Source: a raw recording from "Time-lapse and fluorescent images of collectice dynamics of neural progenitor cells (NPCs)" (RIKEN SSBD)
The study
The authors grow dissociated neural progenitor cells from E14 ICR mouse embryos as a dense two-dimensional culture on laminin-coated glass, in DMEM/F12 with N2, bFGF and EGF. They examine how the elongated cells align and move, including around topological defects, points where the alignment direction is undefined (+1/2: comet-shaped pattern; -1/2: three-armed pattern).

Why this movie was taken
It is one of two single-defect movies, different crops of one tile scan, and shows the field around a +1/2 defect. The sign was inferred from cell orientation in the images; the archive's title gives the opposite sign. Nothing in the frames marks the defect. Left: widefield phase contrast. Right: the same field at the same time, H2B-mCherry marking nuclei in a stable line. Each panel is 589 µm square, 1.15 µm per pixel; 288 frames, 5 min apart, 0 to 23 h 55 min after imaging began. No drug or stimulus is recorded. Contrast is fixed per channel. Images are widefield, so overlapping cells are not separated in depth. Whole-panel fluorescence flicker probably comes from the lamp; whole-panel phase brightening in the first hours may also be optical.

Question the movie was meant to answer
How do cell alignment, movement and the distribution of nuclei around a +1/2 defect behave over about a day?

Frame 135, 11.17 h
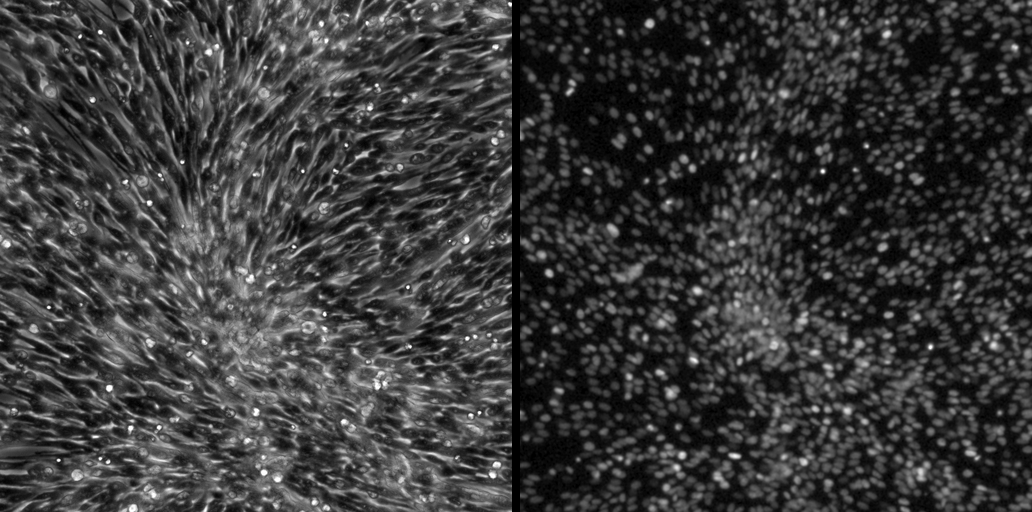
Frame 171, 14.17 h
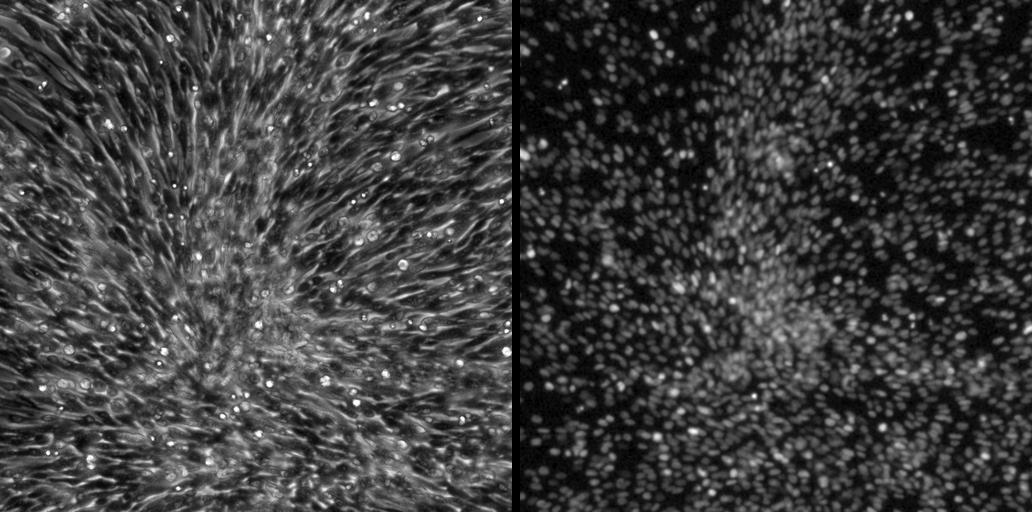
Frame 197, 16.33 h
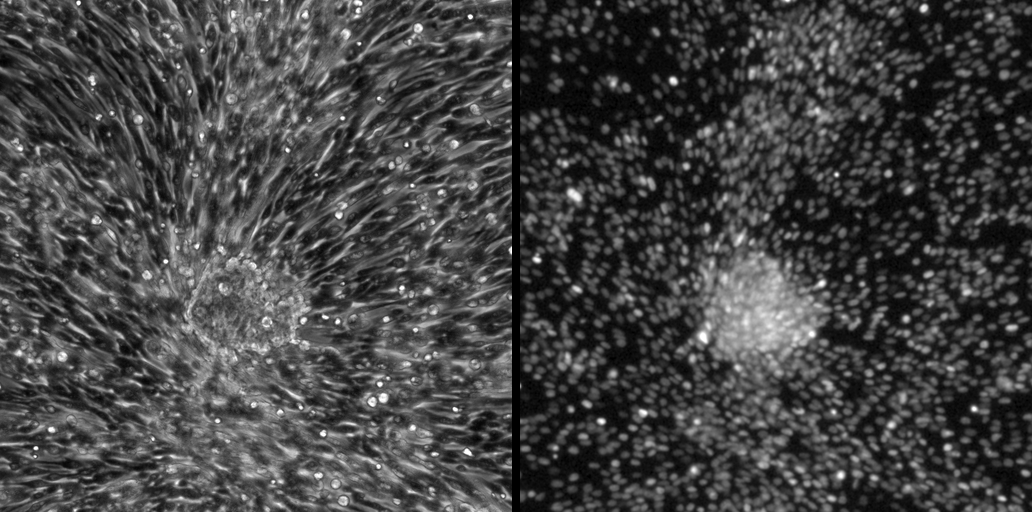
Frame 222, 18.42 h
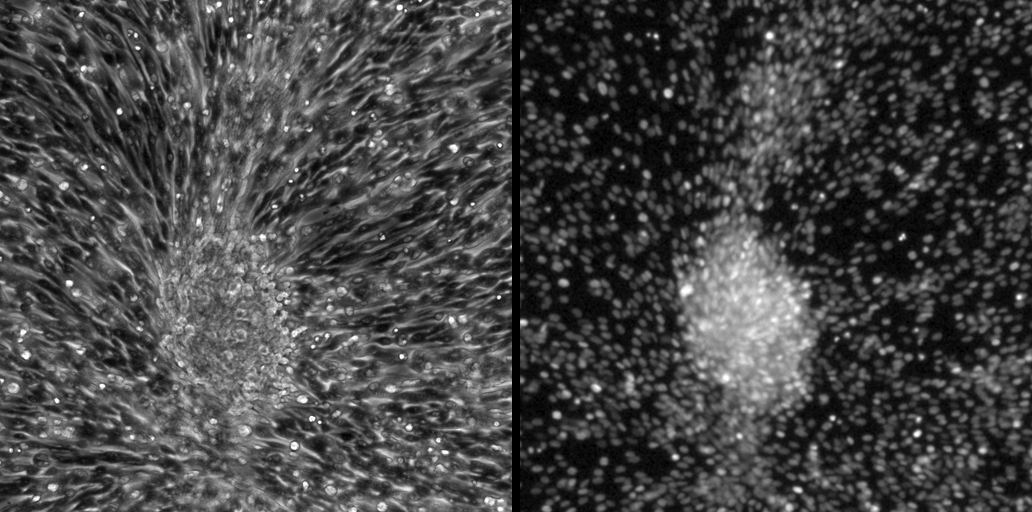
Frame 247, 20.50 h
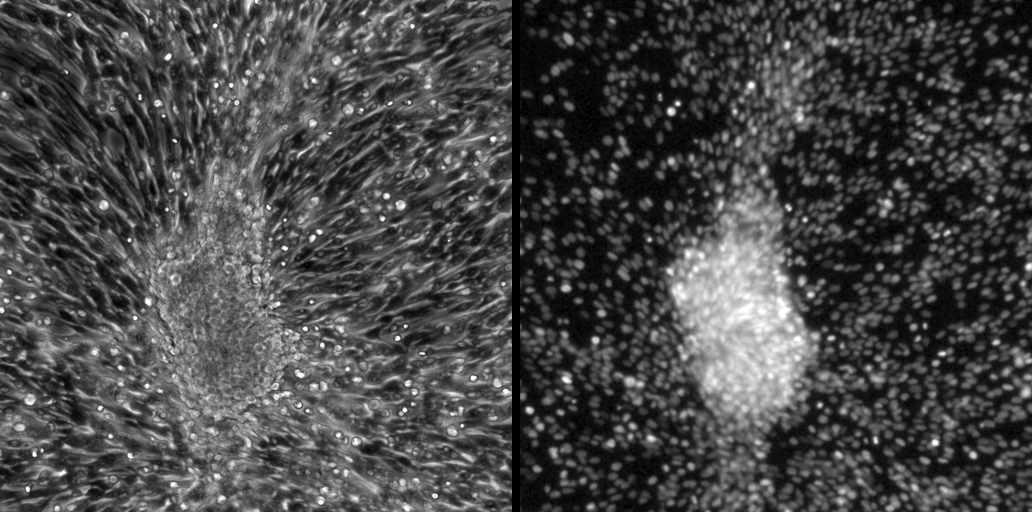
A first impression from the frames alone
Net inflow spreads from the tail to both flanks only once the mound exists. Seen in the movie and recorded in my notes: before 14 h nuclei on the flanks show almost no net approach. The right flank begins drifting inward at about 15 h, and by 17-18 h both flanks do so at about 20-30 µm/h. Inference: the original tail-to-core flow of an extensile +1/2 defect does not predict this, so the mound may add a new pull through traction on neighbours, a secreted attractant or spindles re-aimed at it. The order of events suggests that the mound causes the flank inflow.

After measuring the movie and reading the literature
Side cells drift steadily inward as mound grows
In the one culture filmed, neural progenitor cells on both sides of a growing heap changed from balanced back-and-forth movement (9 to 13 hours) to a lasting drift towards it (from about 16 hours), but the left side had drifted in just as strongly for a while before any heap existed, and whether the heap causes the later drift is untested.

First, what speaks against the finding. One mound was filmed, its removal cannot be tested, and the left flank drifted inward as strongly at 6-8 h, without a mound (139 of 209 tracks net inward), as at 17-19 h (128 of 194; PIV agrees). So flank inflow does not appear "only once the mound exists". PIV also fails to show the right-flank start at 14-16 h that tracking shows.

What is seen is a change from balanced to sustained inflow. Cells lie in a comet-shaped +1/2 pattern and shuttle along their axes at about 40 um/h both ways. From 9 to 13 h the tail feeds the core at 13-19 um/h, while the flanks are near balance: 205 of 378 right and 177 of 346 left tracks move net inward. A mound then rises, from a radius of about 46 um at 13 h to 105 um at 18 h. By 17-19 h the flank counts are 129 of 180 and 128 of 194, with mean inflow of about 20 um/h on the right and 13 on the left at 17-18 h. The left is slower than the first reader stated, although the tracker under-reads imposed flow. Inflow stays positive to the end. Onset moves outward on the right (2.6 h per 100 um) but not measurably on the left. The -1/2 field shows no such convergence, but it lacks both the sign and the mound.

How the bias arises is partly visible. Cells do not re-aim and scarcely move across their axes. Outward movers become fewer and slower, inward movers more numerous, at steady flank density. A simulated absorbing mound is too weak, with or without random refilling. Directed, pressure-driven refilling and active attraction were not separated, and reversal rates are inconsistent: strict tracks have the opposite sign at 15-18 h.

The first reader's reasoning that defect flow cannot predict flank inflow is wrong under anisotropic friction, the published account for these cells: I find that motion confined to the axis of an ideal +1/2 pattern has the same directions for defect drive and radial pull. Together with the early left-flank inflow, this leaves fluctuating defect flow a serious rival (about 0.35) beside mound-driven recruitment (about 0.45).

Tail inflow, accumulation and mounds are known; the nearest paper I opened is PMC10019763. What may be new is the time course only. I could not open the source paper. Several mounded and unmounded +1/2 defects, or a preformed aggregate, would decide.

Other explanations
1. Defect flow with anisotropic friction that fluctuates and strengthens as the sheet crowds, mound not needed (about 0.35). FOR: this is the published account of the lopsided flow in these cells and gives net influx. My derivation: for an ideal +1/2 director with motion only along the axis, a tail-to-head active force and a radial pull have identical directions, so the first reader's claim that defect flow does not predict flank inflow fails for this model, and the sector pattern cannot decide. The left flank was as biased at 6-8 h without a mound. AGAINST: both flanks balanced at 9-13 h on an established +1/2 pattern while the tail ran at 13-19 um/h; sustained two-flank inflow coincides with the mound; right onset spreads outward.

2. Passive trap, with or without random refilling (about 0.1). FOR: outward traffic falls most; strict reversals are not inward-biased at 15-18 h (0.164 in-to-out against 0.082 out-to-in). AGAINST: simulated bias too small.

3. Attractant or long-range traction (unresolved within the leading case). FOR: late reversals favour inward (far flank 0.26 against 0.115 at 18-21 h). WEAK: strict tracks give 0.156 +/- 0.044 against 0.081 +/- 0.023, then 0.271 +/- 0.085 against 0.104 +/- 0.030, and the opposite sign at 15-18 h; linking errors inflate reversals of the minority class.

4. Spindles re-aimed at the mound (below 0.05): axis-radius alignment barely changes on either flank.

5. Drift, tracking or wrong-centre artefact as the whole effect (about 0.03): checks.

6. Influence of the second +1/2 defect low in the frame until about 9 h could explain the early inflow; not tested.

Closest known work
NEAREST OPENED: PMC10019763, C2C12 and RPE1 crisscross bilayers; it also summarises the NPC tail-to-core flow, anisotropic friction and mounds. Same: asymmetric flow at a +1/2 defect, accumulation, then 3D growth. Differs: contractile cells, flow at the head, and no later flank recruitment in the passages read. Left as new: only the time course, balanced flanks becoming a sustained two-flank inflow as one mound expands.

PMC11754464 (opened), Myxococcus: net influx at a +1/2 defect precedes a second layer, driven mainly by polarity fluctuations of reversing cells. Same: back-and-forth cells, fluctuating influx; this also supports rival 1. Differs: bacteria, minutes, influx before layering.

PMC10372565 (opened), fibroblasts at imposed defects: density through division; cites the NPC work as migration-driven. PMC12247727 (opened), gliomas, PMC8791053 (opened), defect-flow theory, and PMC13594122 (opened), myoblast fusion at +1/2 defects: no mound-triggered inflow in the passages read.

Copenhagen et al. 2021 and Guillamat et al. 2022 were unavailable.

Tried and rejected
Drift subtracted, pattern stays. Defect core tracked hourly, same convergence. Tracker: flanks read an imposed 15 um/h as about 9-12; reversed movie mirrored. Re-aimed spindles: none. Passive trap: too weak; with random refilling, too weak still. Outward spread on both flanks: not upheld on the left, where an earlier half-rise measure had suggested it. Reversal bias as proof of attraction: not robust. Strict "only after the mound": rejected for the left flank. Extra defects inside the late mound not used.

COULD PROCESSING PRODUCE IT? Widefield projection hides cells above or below the mound, so outward movers emerging at its rim may be missed and near ratios inflated; the bins beyond 175 um, where the mean mound radius is at most about 117 um, still show the bias. Averages over sectors and hours hide left-right and short-lived differences. The crop ends about 267 um left of the mound, limiting the far-left bin. None of these explains reversal of sign in time on both flanks.

